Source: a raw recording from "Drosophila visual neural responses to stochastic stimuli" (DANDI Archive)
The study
The authors alter ion channel expression in single neuron types of the fly's motion-detection circuit and ask how the timing of excitatory and inhibitory inputs affects the speed tuning of the direction-selective T4 and T5 cells.

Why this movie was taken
The collection records neural responses in control and manipulated flies. This is a living female Drosophila melanogaster with RNAi against the potassium channel slowpoke in Tm3, an excitatory input to T4. Two-photon imaging (930 nm excitation) of Tm3 axons in the optic lobe; GCaMP6f brightens as calcium rises. Single fluorescence panel, fixed contrast, gamma 0.9, 1 px smoothing, enlarged 2x. Each of the 195 frames averages 4 raw frames, about 0.31 s apart, so faster changes are blurred. The clip runs 0 to 59.69 s at the stated 13 Hz (a header says 3 Hz, taken to be an error), an excerpt from late in the recording. Visual stimuli were used in the session, but what was shown and when is not stored. Horizontal stripes or uniform flicker are probably stray stimulus light. Frames appear already motion-corrected, which can leave black margins and jumps; bleaching is uncorrected. Scale not recorded; the picture may be rotated or mirrored.

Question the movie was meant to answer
How does calcium in Tm3 axons vary over time and between places during a visual-stimulus session when slowpoke is targeted?

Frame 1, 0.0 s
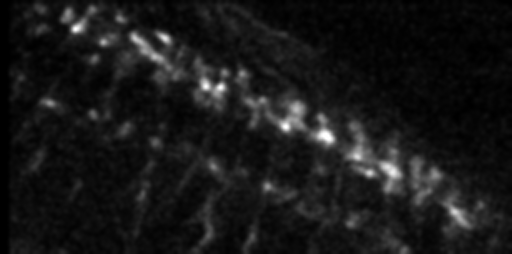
Tm3 neurons relay brightness increases through the fly's medulla. In other work, L1 falls silent as light rises, releasing Tm3 from inhibition; this inversion is spread over several synapses, using glutamate (GluClα) and GABA (Rdl) receptors [PMC6845231]. Tm3 depolarizes, and calcium entering its terminals triggers acetylcholine release onto T4 dendrites in layer M10. T4 compares this fast excitation, shared with Mi1, with differently timed inputs from neighbouring columns, so Tm3 kinetics help set its speed tuning. Slowpoke encodes the BK channel, which opens with depolarization and calcium and helps repolarize the membrane. Knocking it down could prolong or reshape the calcium signal, though without a control, this movie alone cannot show that.

Here the Tm3 terminals form an oblique row of swellings, probably the M9/M10 output layer, with clusters spaced at intervals that suggest repeating columns. Thin neurites run roughly perpendicular to one side, as expected of axons crossing the medulla. Their dimmer varicosities line up in a second band parallel to the row, probably Tm3 processes in another medulla layer. Faint fibres beyond the row may be axons continuing toward the lobula.

GCaMP6f is brightest in compact boutons and weak in the connecting neurites, so the terminals hold more indicator, more calcium, or both. Neighbouring boutons differ strongly, but one frame cannot separate activity from expression, bouton volume or focus; whether they are resting or responding remains open.

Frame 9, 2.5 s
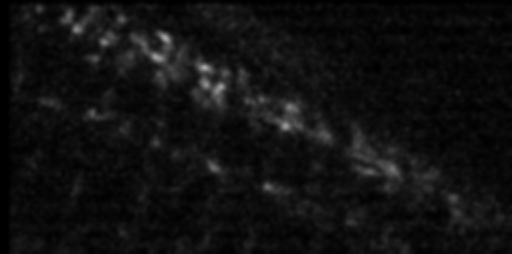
Tm3 terminals rise and fall together here, then lose most of their GCaMP6f signal, as expected if a shared excitatory drive fades or inhibition returns. The row brightens at 0.3 s, eases by 0.9 to 1.2 s, brightens again at 1.5 s, and drops steeply by 2.2 s, dimming further at 2.5 s. The first frame therefore caught the terminals well above this low level, which partly answers whether they were resting.

The fall is uneven: boutons toward the lower end of the row almost fade out, while clusters nearer the upper end keep more signal. The lower terminals also start falling first, by 1.8 s. Columns viewing different parts of the visual field may be receiving different light histories, although different clearance rates or a tilted shift in focus could also contribute. The crossing neurites dim too, so the change is not confined to terminals.

A simple dimming of the screen is not the obvious cause: the haze away from the cells, probably stray stimulus light, does not fall as the terminals do. The bright parts of a changing pattern may have stopped arriving, letting inhibition return while pumps clear calcium. The stimulus is unknown, and bleaching cannot explain the recovery at 1.5 s.

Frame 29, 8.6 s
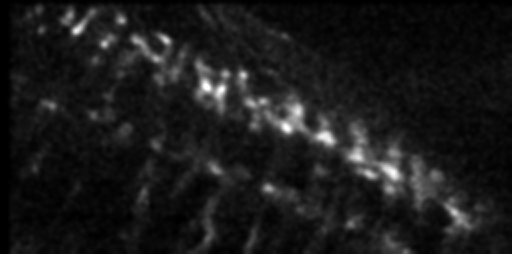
Tm3 terminals first settle into a low-calcium state, then nearly the whole row is driven together. GCaMP6f keeps falling after 2.5 s and stays low from about 3.1 to 6.5 s, longer than the indicator's own decay would explain, so excitatory drive was probably withheld. The terminals then climb over about two seconds, doubling by 7.4 s and rising further by 8.6 s.

The same boutons fade and return in place while the surrounding tissue stays dark, which favours calcium over a lasting focus shift. Recruitment is not simultaneous: the lowest terminals have made most of their gain by 7.1 s, when the upper clusters have made roughly a third. The uppermost terminals also change least overall, perhaps because their columns saw a weaker light change.

The crossing neurites rise with the terminals, so calcium increases along the axons too, as expected of depolarization spreading through the cell. The stray light was steady during the quiet period and starts to fluctuate around the same level as the terminals rise. A pattern or flicker that begins from an already lit screen is therefore a likelier trigger than lights coming on; its bright parts would silence L1, and T4 would receive more acetylcholine. Whether slowpoke loss shapes this slow build-up cannot be judged without the stimulus and a control.

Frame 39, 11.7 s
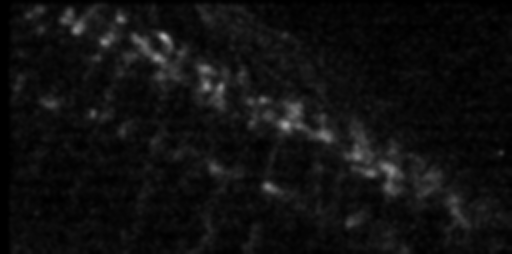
Tm3 terminals hold high calcium for about 2.5 s, then lose it quickly. GCaMP6f dips at 9.2 and 10.2 s, is strongest at 10.5 s, and falls steeply between 11.4 and 11.7 s across terminals and crossing neurites. In other work Tm3 responds only transiently to flashes lasting seconds [PMC6845231], so this rippling plateau probably reflects repeated drive, although slowpoke knockdown could also prolong it. The final drop shows that calcium can still be cleared within about a second once drive ends, probably as inhibition downstream of L1 returns.

Columns are not in step: several lower boutons are brighter at 8.6 s, while clusters in the upper half are still strong at 10.8 s, when the lowest have already weakened, and the uppermost keep more signal at 11.7 s. Different local light histories could explain this stagger.

Focus is not perfectly constant: a fine neurite beneath the middle terminals shows at 9.2 and 11.7 s as neighbours dim. Small ripples are therefore uncertain, but the widespread collapse still looks mainly like falling calcium.

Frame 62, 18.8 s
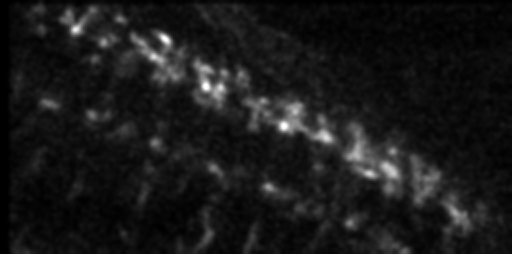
Tm3 terminals repeat the earlier cycle, with several seconds of low calcium and then a nearly row-wide surge. GCaMP6f falls for about half a second after 11.7 s, stays low to 16.3 s apart from a small bump near 13.2 s, rises from 16.6 s to a first peak at 17.8 s, and after a brief dip is high again at 18.8 s. The previous surge began about 10 s earlier and the falls are similarly spaced, so a repeating stimulus is a plausible driver, though two cycles are not proof. The strong recovery rules out bleaching as the cause of the low phase. The stray light averages much the same in both phases but is steady only in the low one, which fits a lit, unchanging screen alternating with a changing pattern better than light alternating with dark.

The stagger along the row also recurs. The lowest terminals have made about three quarters of their rise by 16.9 s, when the upper and middle clusters have made only about a quarter, probably because columns meet the light change at different times.

The crossing neurites are strongest at 17.5 to 17.8 s and ease by 18.8 s as most terminals brighten. Thin axons may load and clear calcium faster than boutons, but a slight focus shift could do the same. Slowpoke's contribution remains untestable here.

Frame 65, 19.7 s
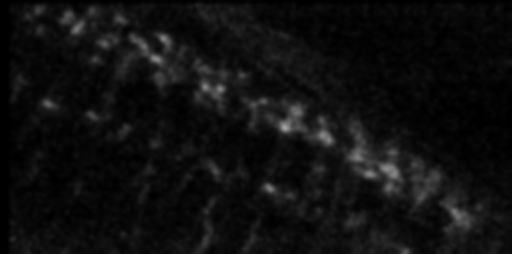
Tm3 terminals start losing calcium within about a second of the surge's peak. GCaMP6f falls progressively from 18.8 to 19.7 s along most of the row, with the brightest boutons in the upper and middle clusters losing the most, whereas many lower terminals keep more signal. At 11.7 s it was the uppermost columns that held on, so the spatial bias is not fixed, which fits changing local light histories better than a permanent difference in expression.

The fall is partial, probably because drive is weakening or L1 inhibition is returning while pumps clear calcium. It could be a dip within a longer response, like the one near 10.2 s. If it continues, this high phase is shorter than the last and weakens the idea of a regular light-dark cycle.

Some crossing neurites dim at 19.4 s and sharpen at 19.7 s, and a fine process emerges beneath the upper clusters as boutons fade, so a small focus shift probably adds to the unevenness.

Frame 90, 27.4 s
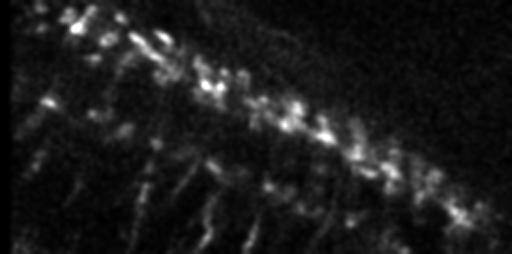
Tm3 terminals complete a third cycle, and its timing now supports a rhythmic drive. GCaMP6f rebounds across the row by 20.9 s, collapses by 22.2 s, sinks to a low state through 26.5 s, then surges by 27.4 s. Surges now recur about every 10 s, as do the steep falls, so my doubt at 19.7 s was misplaced: that decline was a dip within the high phase, like those near 1 and 10 s. A repeating stimulus is more likely than spontaneous synchrony. The low phase is not darkness: stray light persists there, steady and at about its average for the high phases, so the drive probably comes from brightness changes within a pattern, whose bright parts silence L1.

The lowest terminals lead again. They are already at about four fifths of their new level at 26.8 s, when the clusters above have made about a quarter of their gain, and the rest of the row catches up at 27.4 s. A lead at the onset of all three surges suggests a fixed difference in timing, from a stimulus reaching those columns first or from faster local responses. Axons brighten too, so calcium rises along the cells. One bouton in the upper-middle cluster stays relatively bright throughout the low phase, perhaps from higher resting calcium, more indicator or focus.

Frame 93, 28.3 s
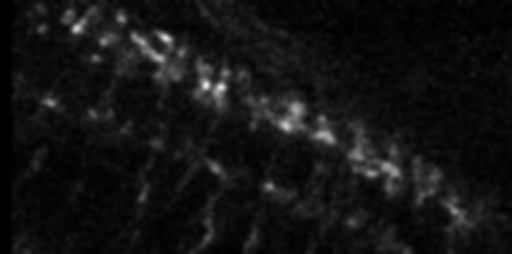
Tm3 terminals hold their surge for only about half a second, then lose calcium along the whole row. GCaMP6f stays near its peak through 28.0 s, with the paired boutons of the upper-middle cluster at least as bright as at 27.4 s, then drops within one frame at 28.3 s. The terminals remain clearly visible, so the drop is partial: drive has probably weakened as L1 inhibition returns, while pumps clear calcium. It may open another dip like that at 19.7 s, though it comes sooner after the surge.

The loss is not simultaneous. Several crossing neurites and the lowest terminals already weaken between 27.4 and 28.0 s while the upper-middle boutons hold. Axons also eased before most terminals after 17.5 s, so this repetition modestly supports faster calcium clearance in thin processes, although a focus shift remains possible. The abrupt drop shows no obvious prolongation of calcium, but cannot exclude a slowpoke effect without a control.

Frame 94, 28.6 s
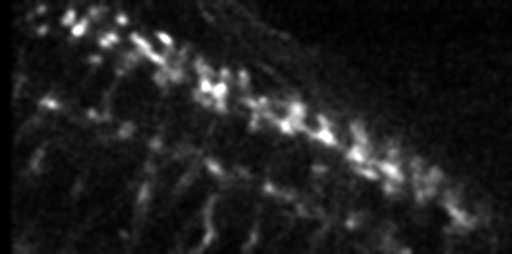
Tm3 terminals recover almost at once, so the loss at 28.3 s was a momentary dip and not the end of this high phase. GCaMP6f nearly doubles along the whole row within one frame, in the upper, middle and lower clusters alike, where the same boutons brighten in place and dim links between them reappear. A brief lapse in drive was probably followed by renewed entry, as when L1 is silenced again, and T4 would receive a second pulse of acetylcholine.

The crossing neurites and their varicosities rise with the boutons, several of the neurites about doubling, as expected if the whole axon is depolarized again. A brief movement of the brain out of focus is a weaker alternative: some uppermost boutons change shape and fine fibres beyond the row sharpen, but the overall pattern of the axons barely changes between the two frames. The one-frame drop is also no faster than GCaMP6f could plausibly follow. It therefore shows no obvious prolongation of calcium after slowpoke knockdown, although it cannot exclude a modest one without a control.

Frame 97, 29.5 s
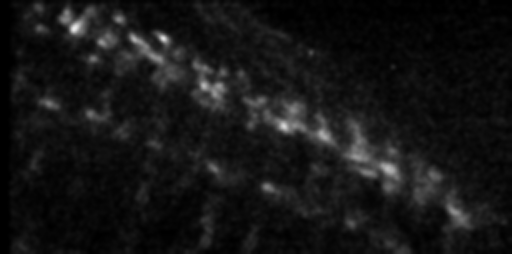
Tm3 terminals lose calcium again along the whole row, this time as a graded decline. GCaMP6f barely changes from 28.6 to 28.9 s, eases by 29.2 s and falls further by 29.5 s. The paired upper-middle boutons hold longest, then lose much of their signal in the last step, while some lower terminals keep relatively more. A fall spread over two frames is what weakening drive would produce, with L1 inhibition probably returning as pumps clear calcium. T4 would then receive less acetylcholine.

This dip comes about two seconds after the surge, as at 19.7 s and roughly ten seconds later, so it is a better match to that dip than the 28.3 s drop I compared with it. A feature repeated within each stimulus cycle could explain both, and a rebound would support that.

Several crossing neurites dim by about half at 29.2 s, ahead of most boutons, as faster clearance in thin axons would produce. One fine process beneath the upper-middle pair sharpens in the same frame, so focus still contributes a little.

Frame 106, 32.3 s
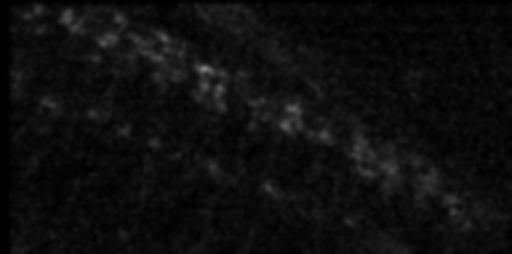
Tm3 terminals recover twice more, then lose most of their calcium as the high phase ends. GCaMP6f keeps falling to 29.8 s, rebounds along the row by 30.2 s, eases through 31.1 s, brightens again at 31.4 s, collapses by 32.0 s and sinks slightly further by 32.3 s. The predicted rebound therefore occurred, and the steep fall again comes about 10 s after the last, strengthening the case for a repeating stimulus.

Within this high phase the terminals reach low points at 28.3, 29.8 and 31.1 s, so the 28.3 s dip looks like one of a series, 1.3 to 1.5 s apart. Three dips are too few to establish a rhythm. Flicker or a moving pattern could repeatedly release and restore inhibition downstream of L1, although frame averaging could alias faster modulation and small brain movements may add to the ripple.

Crossing neurites nearly vanish with the terminals, as expected if drive ends across the whole cell. Most signal disappears within 0.6 s, so calcium clearance remains quick despite slowpoke targeting, but a modest prolongation cannot be excluded.

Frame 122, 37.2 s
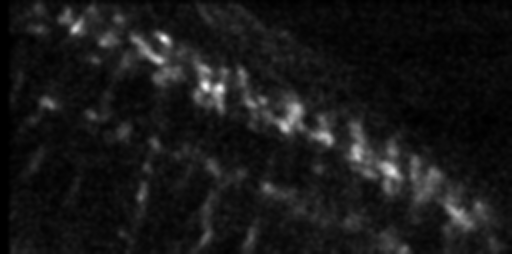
Tm3 terminals pass through another low-calcium phase and then surge together, a fourth cycle on the same schedule. GCaMP6f sinks a little further after 32.3 s, especially in the lower terminals, stays low through 36.3 s, and by 37.2 s is strong along the whole row. Surges thus keep arriving about 10 s apart, which strongly favours a repeating stimulus. The stray light's average level is little different between the phases, so the trigger is probably the start of a changing pattern whose bright parts silence L1, not a lasting increase in light. The lowest terminals again lead, already past half of their rise at 36.9 s when the clusters above have made a quarter or less. Crossing neurites reappear with the terminals, so the rise again includes the axons, and T4 would receive renewed acetylcholine across many columns.

The upper-middle bouton that stayed bright in the previous low phase does so again. It less than doubles in the surge, while the paired boutons just below become among the strongest. Extra indicator alone should scale its response up too, so high resting calcium, weak local drive or a slight focus difference now seems likelier. The rise takes under a second, and nothing here isolates a slowpoke effect.

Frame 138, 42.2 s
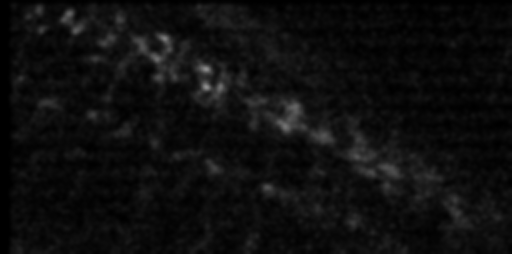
Tm3 terminals complete a fourth high phase of about five seconds, then lose calcium together. GCaMP6f dips at 38.2 s, recovers to its strongest level here at 39.1 s, stays high to 40.0 s, dips at 40.6 s, rebounds partly at 41.2 s and collapses by 42.2 s, again about 10 s after the last steep fall. The crossing neurites rise and dim with the boutons through the larger swings, then almost vanish, so drive probably changes throughout the cell.

The last rebound is mainly in the middle and lower terminals, while the paired upper-middle boutons barely recover; yet upper clusters keep more signal after the collapse. Columns probably receive the same drive at different times, though small focus shifts may contribute.

Faint stripes return with the low phase. If they are stray stimulus light, their steadiness at about the high phases' average level indicates a lit but unchanging screen, alternating with moving or flickering contrast that drives the rippled high phases. Tm3 would then fall quiet because brightness stops changing, and not because darkness arrives. Any slowpoke effect on clearance remains unresolved.

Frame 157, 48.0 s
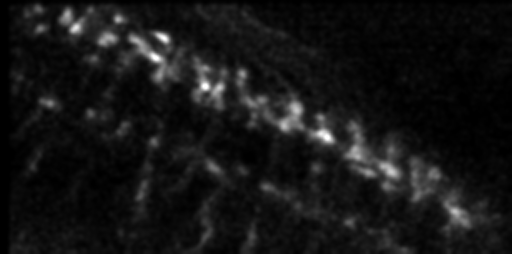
Tm3 terminals spend about four seconds in low calcium, then begin a fifth surge on the 10 s schedule, so a repeating stimulus remains the best explanation. GCaMP6f sinks slowly after the collapse, is near its lowest from 44.9 to 45.8 s, barely recovers by 46.5 s, jumps at 46.8 s, falls back at 47.4 s and is strong along the whole row by 48.0 s. The surge therefore starts with a short false start: a first pulse of drive, a lapse, then stronger drive. The stray light also dims at 47.4 s and recovers by 47.7 s, which fits a brief darkening followed by a light increase that releases Tm3 again.

The first pulse is strongest at the lower end. At 46.8 s the lowest terminals make about nine tenths of their rise, while the upper clusters make less than a fifth and gain mostly after the lapse, another sign that columns are not recruited together.

The upper-middle bouton that outshines its neighbours in low phases behaves differently: it does not join the first pulse, dims by nearly half at 47.4 s as the stray light dims, and returns by 48.0 s. Loss of calcium when light briefly falls would explain this, so sustained calcium in a lit screen deserves more weight than a fixed focus difference.

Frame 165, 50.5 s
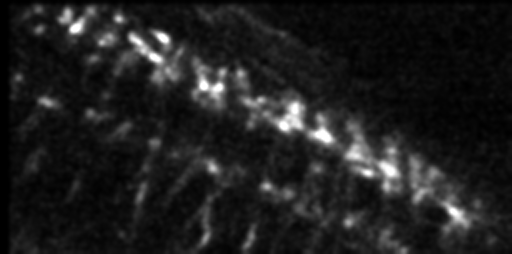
Tm3 terminals stay in their fifth high phase, with calcium rippling around a high level and ending above where it began. GCaMP6f eases at 48.3 s, peaks at 48.6 s, falls to a deeper dip at 49.2 s, rebounds within one frame and is strongest in most middle terminals at 50.5 s. Each rebound would bring T4 another pulse of acetylcholine. Although dips also occurred in earlier high phases, they do not fall at the same points after each surge, so the brightness changes driving them probably differ from one presentation to the next.

The row is not uniform: the lowest terminals are already very bright at 50.2 s, while the upper-middle pair is in a shallow dip and recovers only at 50.5 s. The lower end also led at the onset of each surge, as expected if a pattern reaches its columns first or if its responses are faster.

Focus may exaggerate the ripple slightly, because fine neurites sharpen in some frames as the boutons blur. The losses between frames are also near the limit of GCaMP6f decay, so they are weak evidence about slowpoke's effect on clearance.

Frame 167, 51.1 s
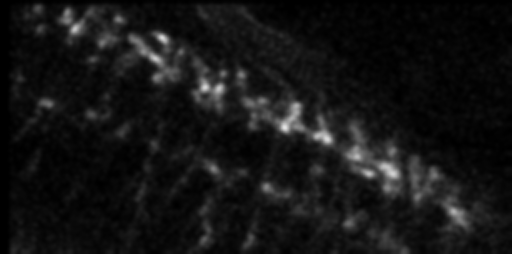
Tm3 terminals lose calcium along the whole row, but only partly and in sequence. GCaMP6f in the middle and lower terminals eases by 50.8 s, with the lowest losing most of what it will lose in that step, while the paired upper-middle boutons stay bright and fall mainly by 51.1 s. The pair also lagged in the preceding rebound, as expected if the same fluctuation in drive reaches their columns later or is followed more slowly there. Drive is probably weakening as inhibition downstream of L1 returns, so T4 would receive less acetylcholine. The stray light dims in the same step, by 51.1 s, which fits a darker moment in the stimulus.

The dip comes a little over four seconds into the high phase, when earlier phases were close to ending. It could therefore be the last dip before a rebound or the start of the final fall, and this interval alone does not decide. The timing of dips within earlier phases is too variable to predict which.

Focus may contribute a little, because a thin process appears beneath the middle terminals and fibres beyond the row become clearer as the boutons dim.

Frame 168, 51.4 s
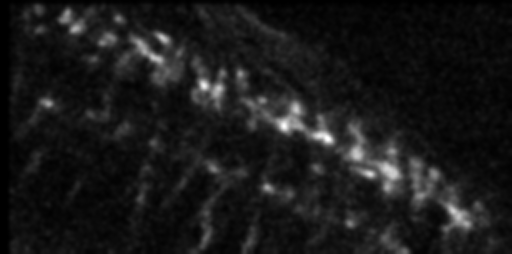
Tm3 terminals begin to regain calcium, but mainly in the lower half of the row, so the dip at 51.1 s was not yet the end of this high phase. GCaMP6f rises most clearly in the lowest branched terminal, by more than a third, and less in the clusters just above it, while the upper-middle pair barely recovers and its neighbours stay level or weaken slightly. The same end of the row has led each surge of this movie, so this looks like a lasting difference in timing between columns. The stray light brightens again in this frame, as expected if a light increase is releasing Tm3 from inhibition, giving T4 more acetylcholine in those columns first.

Several crossing neurites also become clearer, as renewed depolarization of the axons would produce. However, fibres beyond the row sharpen and fine branches appear around the lowest terminal, so a small focus shift may exaggerate this one-frame gain. Slowpoke's effect remains unresolved.

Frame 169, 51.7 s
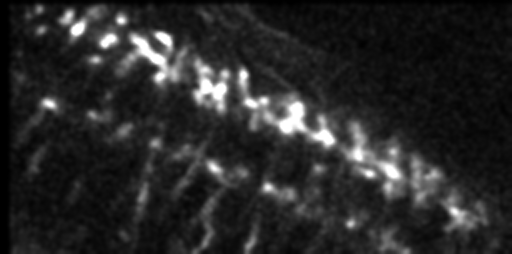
Tm3 terminals now give their strongest response of the movie, and the stimulus itself appears to have changed. The haze across the whole field, including places without labelled cells, rises above any earlier level, as expected if it is stray light from a screen that has stepped to full brightness. A light increase seen by every column would silence L1 together and release Tm3 all along the row, and T4 would receive a large pulse of acetylcholine. The added haze is far too small to account for the boutons' gain.

GCaMP6f jumps most in the upper-middle pair, in the clusters on either side of it and in the uppermost boutons, which had not yet recovered at 51.4 s. The lowest branched terminal, which led then, rises only a little further. The lower end's head start is therefore still visible, although many boutons now saturate the display, so their true gain is larger than it looks. The persistently bright upper-middle bouton more than triples.

Crossing neurites and their varicosities strengthen too, as depolarization along the axons would produce. Fine stalks between boutons and a thin process beside the upper clusters also become visible, probably because more calcium lights them up, with focus a minor possibility.

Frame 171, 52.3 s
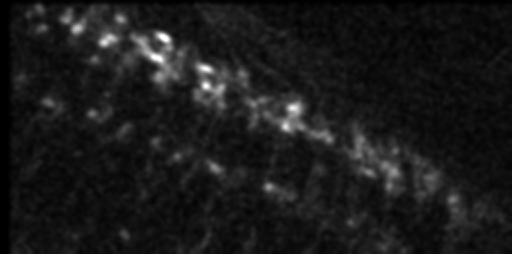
Tm3 terminals now lose calcium along the whole row while the light apparently stays on: the haze that rose at 51.7 s remains at its highest level. The fall is therefore what a transient response to a sustained light increase looks like, as Tm3 shows for flashes in other work [PMC6845231]. Inhibition or adaptation probably curtails the drive, pumps clear calcium, and T4 would receive less acetylcholine although the screen is still bright. The fall also comes about 10 s after the last collapse, so the end of the patterned stimulus may coincide with the step.

GCaMP6f falls in two successive steps, at 52.0 and 52.3 s. The lowest terminals and the crossing neurites lose half their signal within about 0.3 s, whereas the upper clusters take roughly twice as long, partly because saturation at 51.7 s hides their early loss. Thin processes, with more membrane per volume, may clear calcium faster, but the lowest boutons match them, so columns probably differ too.

The persistently bright upper-middle bouton barely declines. The fall elsewhere gives no clear sign of prolonged calcium after slowpoke targeting, but cannot exclude it without a control.

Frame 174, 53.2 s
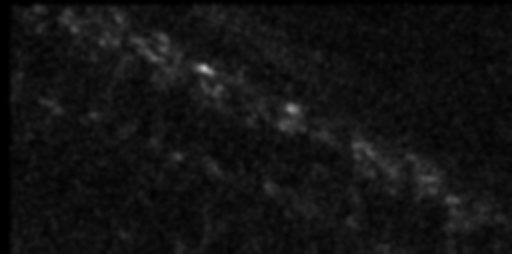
Tm3 terminals continue to clear calcium without a rebound, although the haze shows no loss of light. Nearly all of the response to the light step is gone within 1.5 s of its peak, so Tm3 here signals the increase and not the steady brightness that follows. GCaMP6f dims at every step, most strongly by 52.6 s, then more gradually through 53.2 s. This tapering is what pumps and exchangers produce once entry stops, with the indicator's own decay adding to the tail, so the tail cannot be assigned to slowpoke knockdown. T4 probably receives progressively less acetylcholine.

Varicosities along the axons fade nearly into background, and the looped upper cluster loses most of its signal, erasing much of the upper clusters' advantage at 52.3 s. That advantage was therefore mostly slower decay.

Two boutons behave differently. The persistently bright upper-middle bouton and one in the middle cluster fade slowly and stay far above their neighbours at 53.2 s. Calcium that is sustained while the light is on would explain this, from a more tonic input, slower local clearance or another cell type labelled by the driver. Their neighbours stay in place, so a focus difference is less likely.

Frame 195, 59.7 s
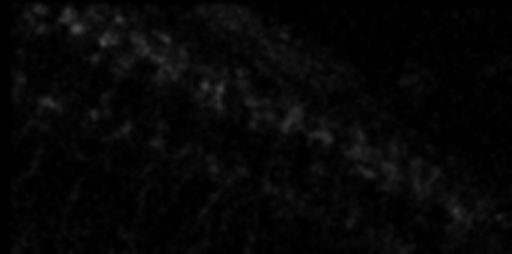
Tm3 terminals stay in low calcium and miss the sixth surge, due near 57 s on the 10 s schedule. The haze that persisted through every earlier low phase collapses between 53.2 and 53.8 s and stays dark, so the screen probably switched off. Tm3 would then lack the light increases that release it from inhibition, leaving little evoked acetylcholine for T4. The missing surge supports a stimulus-driven rhythm over an intrinsic oscillation, and slowpoke knockdown produces no visible row-wide activity here without it.

GCaMP6f in the row, apart from the haze, sinks to about two thirds of its level in the earlier lit low phases and then stays nearly flat to 59.7 s. Tm3 terminals therefore seem to hold some calcium on a steadily lit screen and lose it in the dark.

The persistently bright upper-middle bouton shows this most strongly. It keeps fading for about a second after the light goes, roughly halving each frame, and ends below its neighbours; the second bright bouton in the middle cluster follows it down. That timing fits clearance of light-sustained calcium better than extra indicator or a focus shift, because the surrounding boutons keep their places. Crossing neurites are faint but still traceable at 59.7 s, so the axons remain in place.

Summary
Tm3 neurons carry brightness increases across the medulla. In other work, light silences L1 and releases Tm3 from inhibition shared between glutamate and GABA synapses [PMC6845231]; calcium entering Tm3 terminals then drives acetylcholine release onto T4.

Here the terminals alternated between about five seconds of high calcium and five of low, together along the row. The movie opened in a high phase that collapsed by 2.2 s. Surges began near 6.8, 16.6, 26.8, 36.9 and 46.8 s, with steep falls by 11.7, 22.2, 32.0 and 42.2 s. Stray light from the screen kept nearly the same average throughout, but was steady in low phases and fluctuated in high ones, so a changing pattern alternating with a lit, unchanging screen is the likeliest driver. At 51.7 s the stray light stepped up and Tm3 gave its strongest response, which decayed by 53.2 s while the light stayed on.

The light went out by 53.8 s, the sixth surge, due near 57 s, never came, and calcium stayed low to 59.7 s. No stimulus record confirms these readings. All durations rest on the 13 Hz rate.

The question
The movie answers this partly. Over time, Tm3 calcium follows a 10 s cycle with faster, irregular ripples, responds transiently to a light step, and sinks lowest in the dark: compare high levels at 0.0 and 51.7 s, the dip at 19.7 s, and low levels at 32.3 and 59.7 s. Between places, the whole row shares the cycle, but the lowest terminals lead every surge and the upper clusters keep signal longer after several falls; crossing neurites nearly vanish in low phases. Recovery through 51.7 s rules out bleaching as the main cause, and movement is small. The effect of slowpoke targeting is not answered. Half-fall times here (about 0.25 to 1.0 s) overlap those in two control flies of the dataset (about 0.3 to 1.3 s), so no prolongation is obvious, but stimuli are unlogged and flies few.

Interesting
1. The lowest terminals lead: at 26.8 s they have made about four fifths of their rise, and the clusters above about a quarter, with the same order in all five surges and again at 51.4 s. A pattern always arriving from one side, or faster responses in those columns, could do this. Confidence is high for the order, low for the cause. Reversing stimulus direction should reverse the order only if the pattern causes it.

2. The brightest response, at 51.7 s, halves within about half a second and is nearly gone by 53.2 s, although stray light shows the screen still bright. Another slowpoke-knockdown fly responds alike to a similar step. Confidence is moderate that this is a transient light-step response. Logged steps in knockdown and control flies would show whether slowpoke changes its decay.

3. One upper-middle bouton outshines its neighbours on a steadily lit screen (32.3 s), barely joins most surges, fades slowly after the light step, and vanishes over about a second once the light goes out (54.2 s). Light-sustained calcium, perhaps from a tonic input or another cell type, fits better than focus or extra indicator. Confidence is moderate. Ratiometric imaging at several steady light levels would test it.

